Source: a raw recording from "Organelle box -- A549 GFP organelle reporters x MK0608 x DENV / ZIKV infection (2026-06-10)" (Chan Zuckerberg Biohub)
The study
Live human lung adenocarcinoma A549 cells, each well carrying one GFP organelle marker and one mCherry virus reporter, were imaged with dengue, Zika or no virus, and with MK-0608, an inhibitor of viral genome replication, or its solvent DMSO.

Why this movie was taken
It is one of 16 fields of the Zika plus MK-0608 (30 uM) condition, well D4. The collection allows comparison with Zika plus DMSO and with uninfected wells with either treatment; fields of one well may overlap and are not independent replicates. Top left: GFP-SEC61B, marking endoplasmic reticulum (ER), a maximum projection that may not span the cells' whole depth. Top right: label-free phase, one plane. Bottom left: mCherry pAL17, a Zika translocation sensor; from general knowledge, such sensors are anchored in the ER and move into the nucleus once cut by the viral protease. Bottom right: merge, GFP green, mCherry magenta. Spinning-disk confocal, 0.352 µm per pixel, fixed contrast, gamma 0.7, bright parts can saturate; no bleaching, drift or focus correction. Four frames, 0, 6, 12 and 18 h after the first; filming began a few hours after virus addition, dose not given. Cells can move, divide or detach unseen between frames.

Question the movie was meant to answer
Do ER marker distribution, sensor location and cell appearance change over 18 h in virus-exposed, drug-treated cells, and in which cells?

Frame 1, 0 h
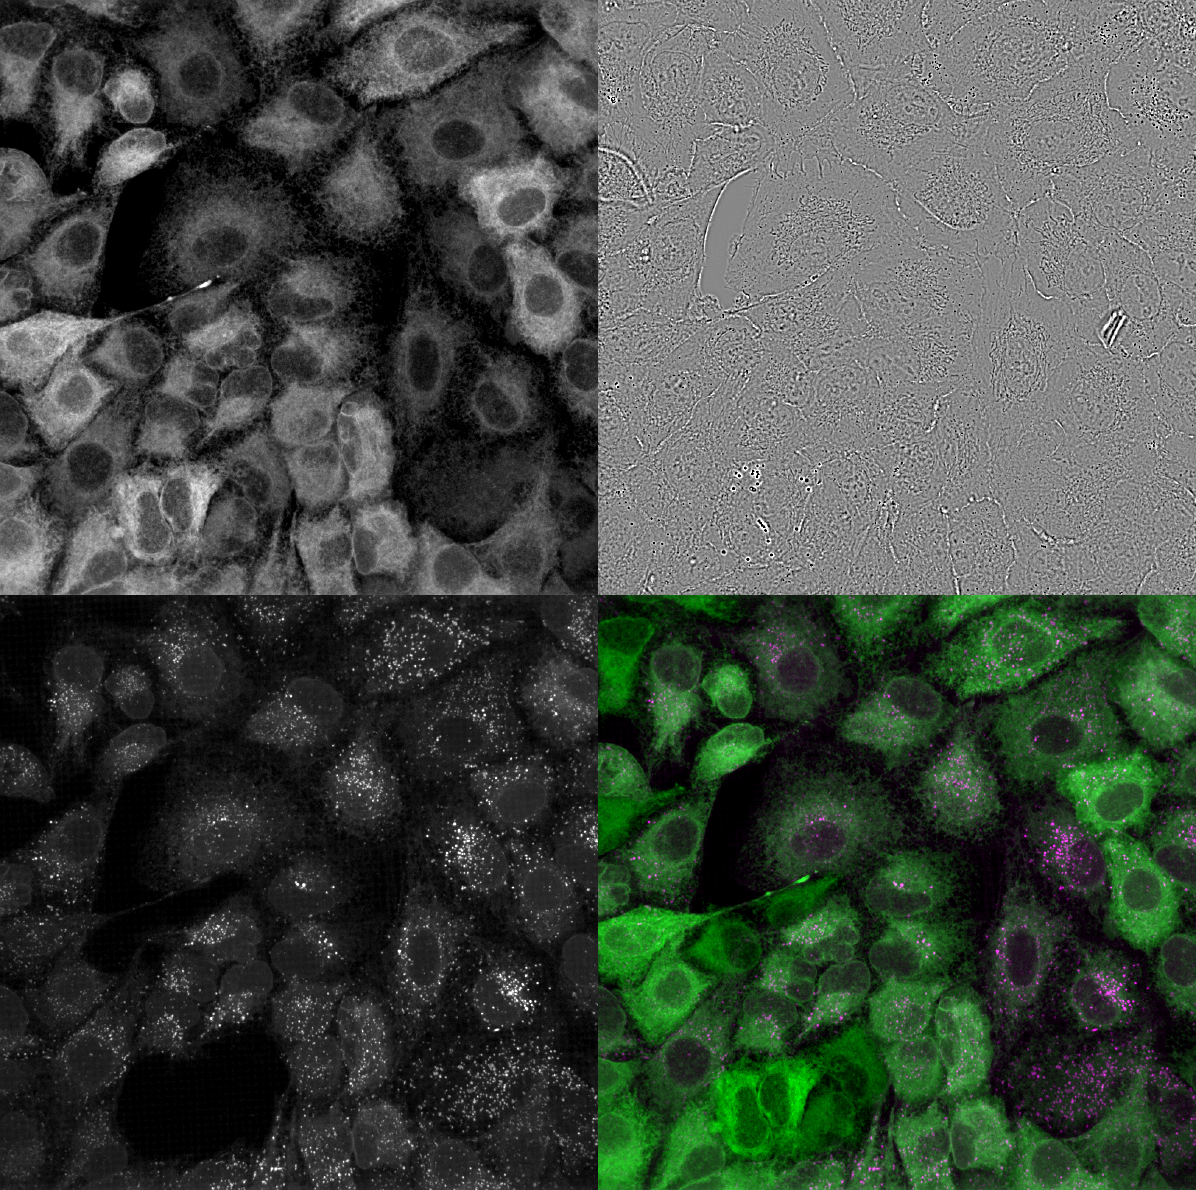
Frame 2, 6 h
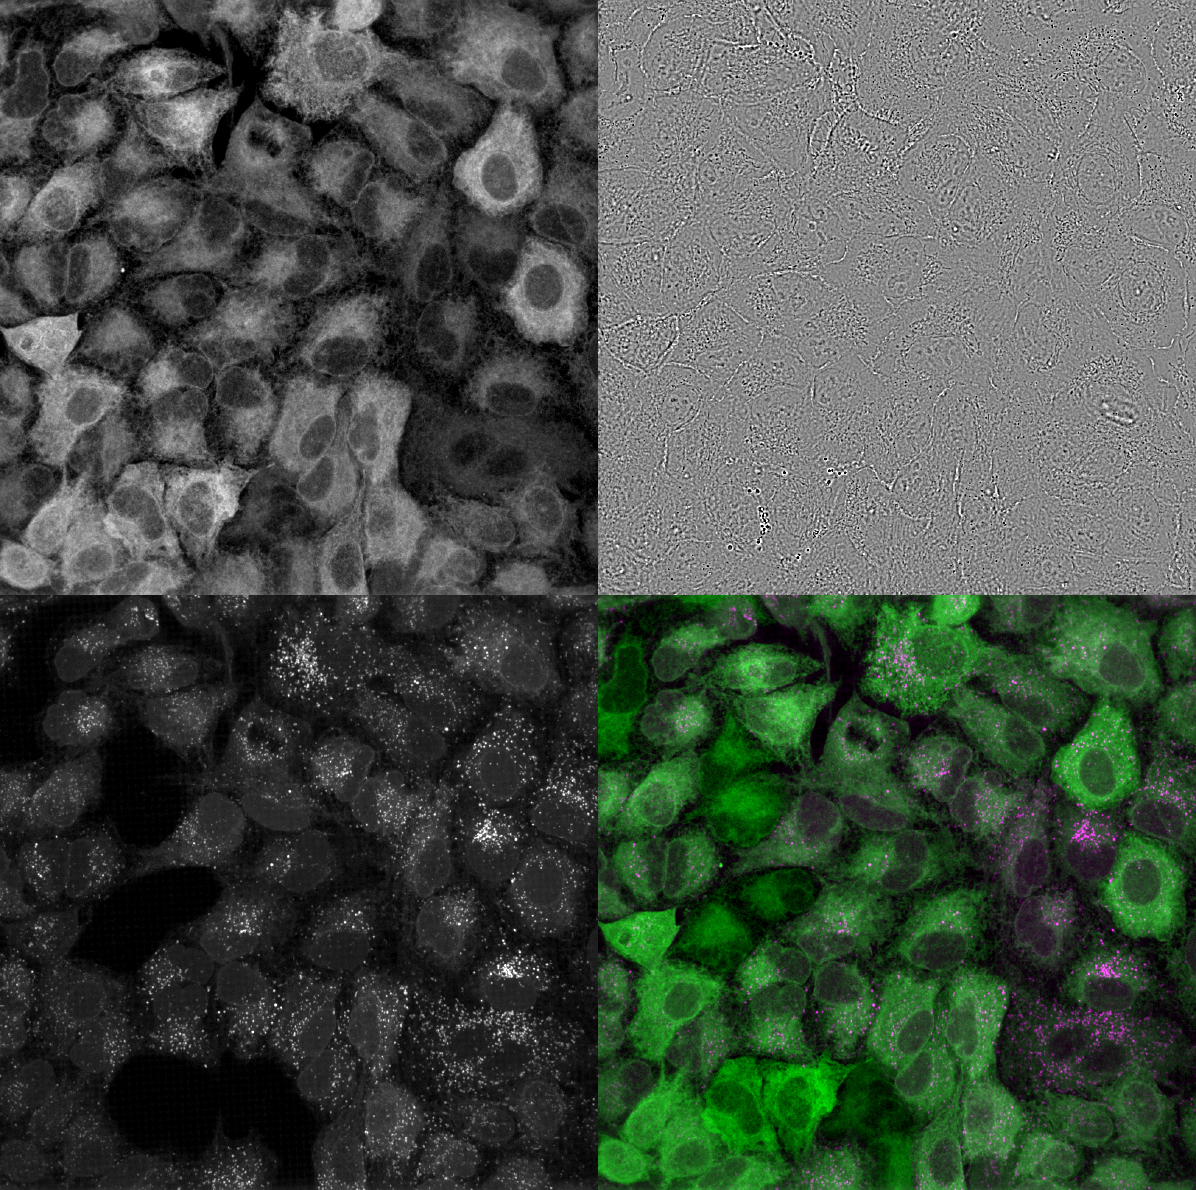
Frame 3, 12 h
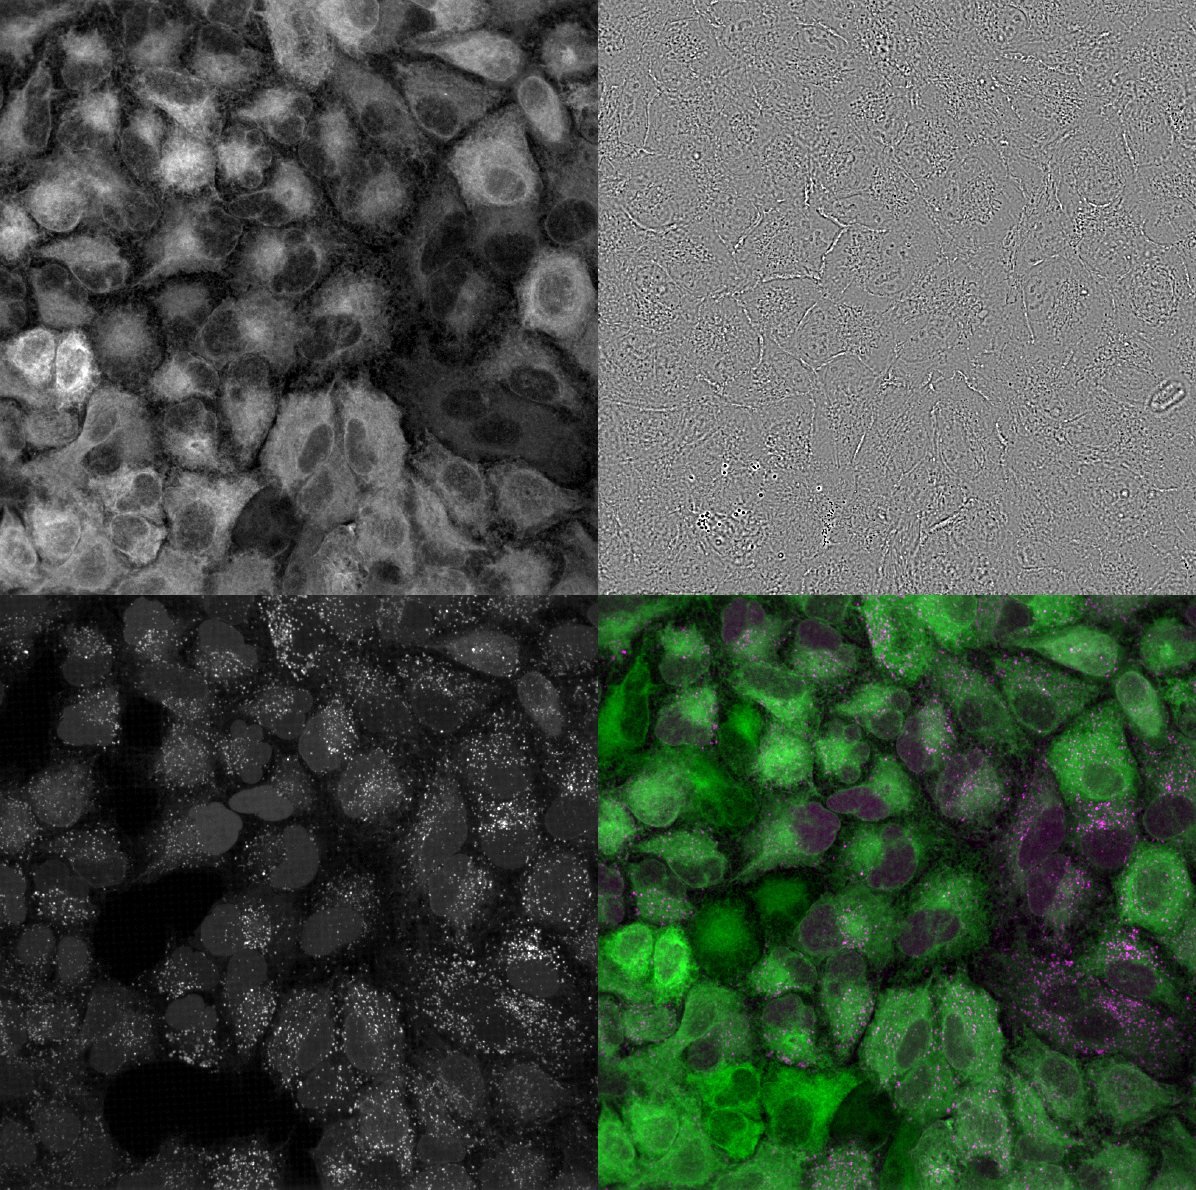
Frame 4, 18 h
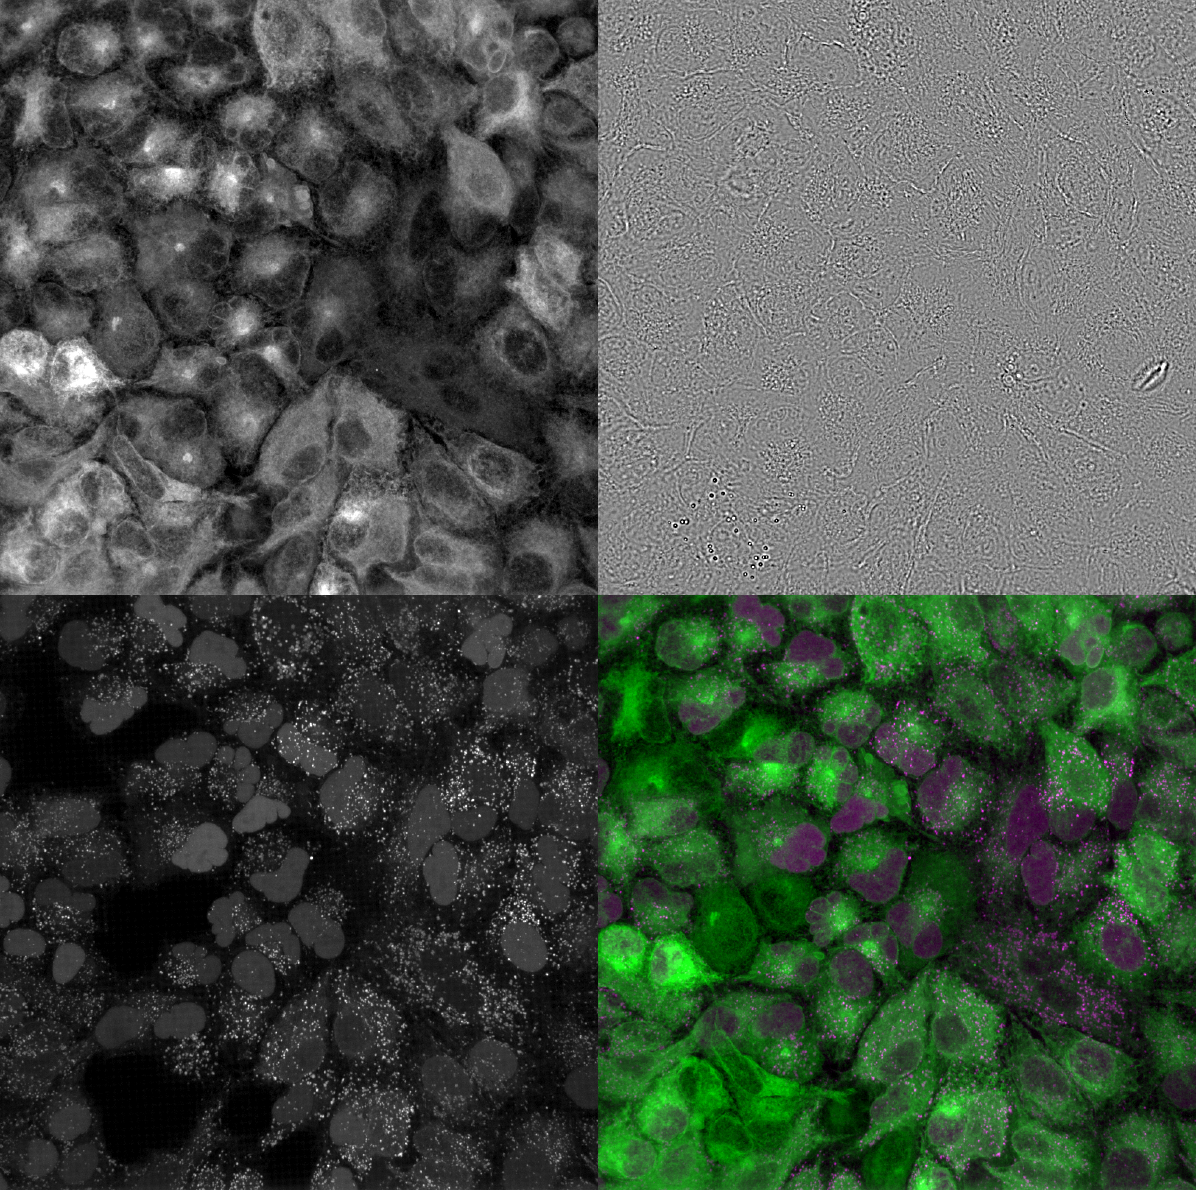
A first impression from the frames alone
ER collapses from a broad juxtanuclear mass to one compact SEC61B focus per cell, including in cells without sensor. At 12 h many cells gather SEC61B broadly beside the nucleus. By 18 h several hold one small, very intense focus. A rounded sensor-negative cell at the left has a small focus while the rest of its ER still looks evenly spread, so a focus may not need bulk ER massing first. A single focus per cell suggests a collecting point such as the microtubule-organising centre. It could be viral replication membrane, an aggresome-like deposit, ER whorls (stacked or reticulated ER), or aggregated GFP-SEC61B. Its presence in sensor-negative cells makes the sensor an unlikely cause. Earlier notes report no such set of foci in the compared uninfected fields, although one cell there carried a bright dot from the start. Identity and link to infection in each cell are inferred.

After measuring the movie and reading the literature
Zika ER clumps appear late under MK-0608
In two fields of Zika-exposed human lung cells given the antiviral MK-0608, one bright clump of endoplasmic reticulum forms beside the nucleus in many cells between 12 and 18 hours of filming, later than in an untreated infected field and almost never in uninfected fields, as published Zika work would predict.

Whether the bright ER bodies hold Zika virus, and whether their cells are infected, is untested: nothing viral but the sensor was imaged, and sensor signal near foci was not above background in the drug-treated fields (at 12 h it was lower). What is seen is narrower, and real.

In this field many cells gain one compact SEC61B body beside the nucleus by 18 h. A detector finds 8, 8, 9 and 27 hits; scored in shuffled unlabelled crops, true foci are 0, 0, 1 and 19. A second field of the well repeats this, 0, 0, 5 and 20. In a DMSO-treated infected field, foci appear sooner, 0 at 0 h and 10 at 6 h, and later bodies are often multiple. Three uninfected fields, two with drug, contain at 18 h one scored focus, a dot present in the same cell from the start. Thus the change follows virus exposure and not drug, in the six fields counted, with one well per condition.

The first reader's 'collapse' is partly right. Of four tracked cells, two narrow from 12 to 18 h (4.9 to 2.1 um; 3.5 to 1.4 um half-width), one was already compact at 12 h, and one does not change. Over unselected masses, broad ones fall as compact ones rise in this field but not clearly in the other. Three of 19 foci lie in cells without detectable mCherry, so the sensor is not required. The rounded sensor-negative cell said to lack earlier massing had a broad mass at 6 and 12 h, so that inference fails. Broad masses alone also occur in crowded uninfected cells and are not specific.

Maximum projection can brighten ER piled up in depth, and saturation limits intensities, but neither readily produces foci only in virus-exposed fields handled the same way.

The best inference is formation of perinuclear ER replication compartments. Live imaging already shows Zika ER clusters merging and converging there, driven by non-structural proteins, and Sec61b-GFP marks dense central ER overlapping dsRNA in infected cells. A dengue reporter study links perinuclear ER gain to sensor translocation. An infection-induced protein deposit is not excluded. The delay in the MK-0608 well fits its known inhibition of Zika, but a difference between wells fits too. What remains new is this late time course in A549 under the drug, from two fields of one well: a modest case of a known effect.

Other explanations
1. Infection-induced aggregate or aggresome-like deposit of ER protein, not replication membrane: about 10%; not excluded by any test here. Stray GFP-SEC61B dots independent of infection: about 5%; one uninfected cell has one, but they do not accumulate.
2. Crowding or rounding making ER look thicker in the projection: about 5% for the compact foci. It probably explains part of the BROAD masses, which also occur in uninfected cells (4-15 broad high-contrast masses per uninfected frame). Against, for foci: dense uninfected fields have none rising.
3. MK-0608 toxicity: <3%; absent in 2 of 2 uninfected plus drug movies, present with DMSO.
4. Sensor-caused deposit: <3%; 3 of 19 foci are in sensor-negative cells.
5. Saturation, focus or drift: <3%; saturated pixels do rise (15, 2, 65, 534), which limits intensity values, but neighbours stay sharp.
6. Well-to-well difference in dose, density or timing instead of the drug causing the delay: cannot tell.
7. Collection at the centrosome: cannot tell; no marker. PMC10754076 reports convergence insensitive to short microtubule disruption.

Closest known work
Nearest: PMC10754076 (opened). Live ER marker in Zika-infected HeLa; ER clusters grow, merge and converge into perinuclear main replication compartments, rising from 16 hpi, >80% of infected cells at 32 hpi; NS1-4B suffices. Same: perinuclear ER concentration over hours of infection. Different: cell line, luminal marker, superresolution, no nucleoside inhibitor; clusters merge, whereas here 6 h frames cannot resolve the route.
PMC7708840 (opened): Sec61b-GFP in Zika-infected U87, fixed 48 h; dense crescent-shaped central ER overlaps dsRNA.
PMC9640912 (opened): live dengue reporter plus ER marker; perinuclear ER signal correlates with nuclear reporter, not in mock.
PMC4862633 (opened): 7DMA, the MK-0608 compound, inhibits Zika (EC50 1.3-20 uM by assay), antigen nearly blocked at 11 uM in Vero; no ER imaging.
PMC6508626, PMC11271582, PMC8435300 (not opened; abstracts): organelle formation separable from RNA replication; its block by another inhibitor; Zika factories of deranged ER.
Left as new: only the live time course of this ER change in A549 under MK-0608, in two fields of one well.

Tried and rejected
First detector without brightness and shape floors: border and nuclear-rim hits, 22 at 0 h. Floored detector still has false hits (8 of 8 at 0 h on scoring), hence the shuffled scoring. Areas printed in a check were multiplied by 4 in error; a check is used. Field-wide p99/median and CV did not follow foci. Near-focus sensor test: null or opposite with drug. Unselected half-width test: noisy, supports narrowing in 1 of 2 drug fields. Projection: GFP is a maximum projection that may miss depth; it can merge ER piled in z into a brighter patch and hide or overlay cells, and I have no z-stack to exclude this per cell. It does not readily explain the difference between infected and uninfected fields processed alike.

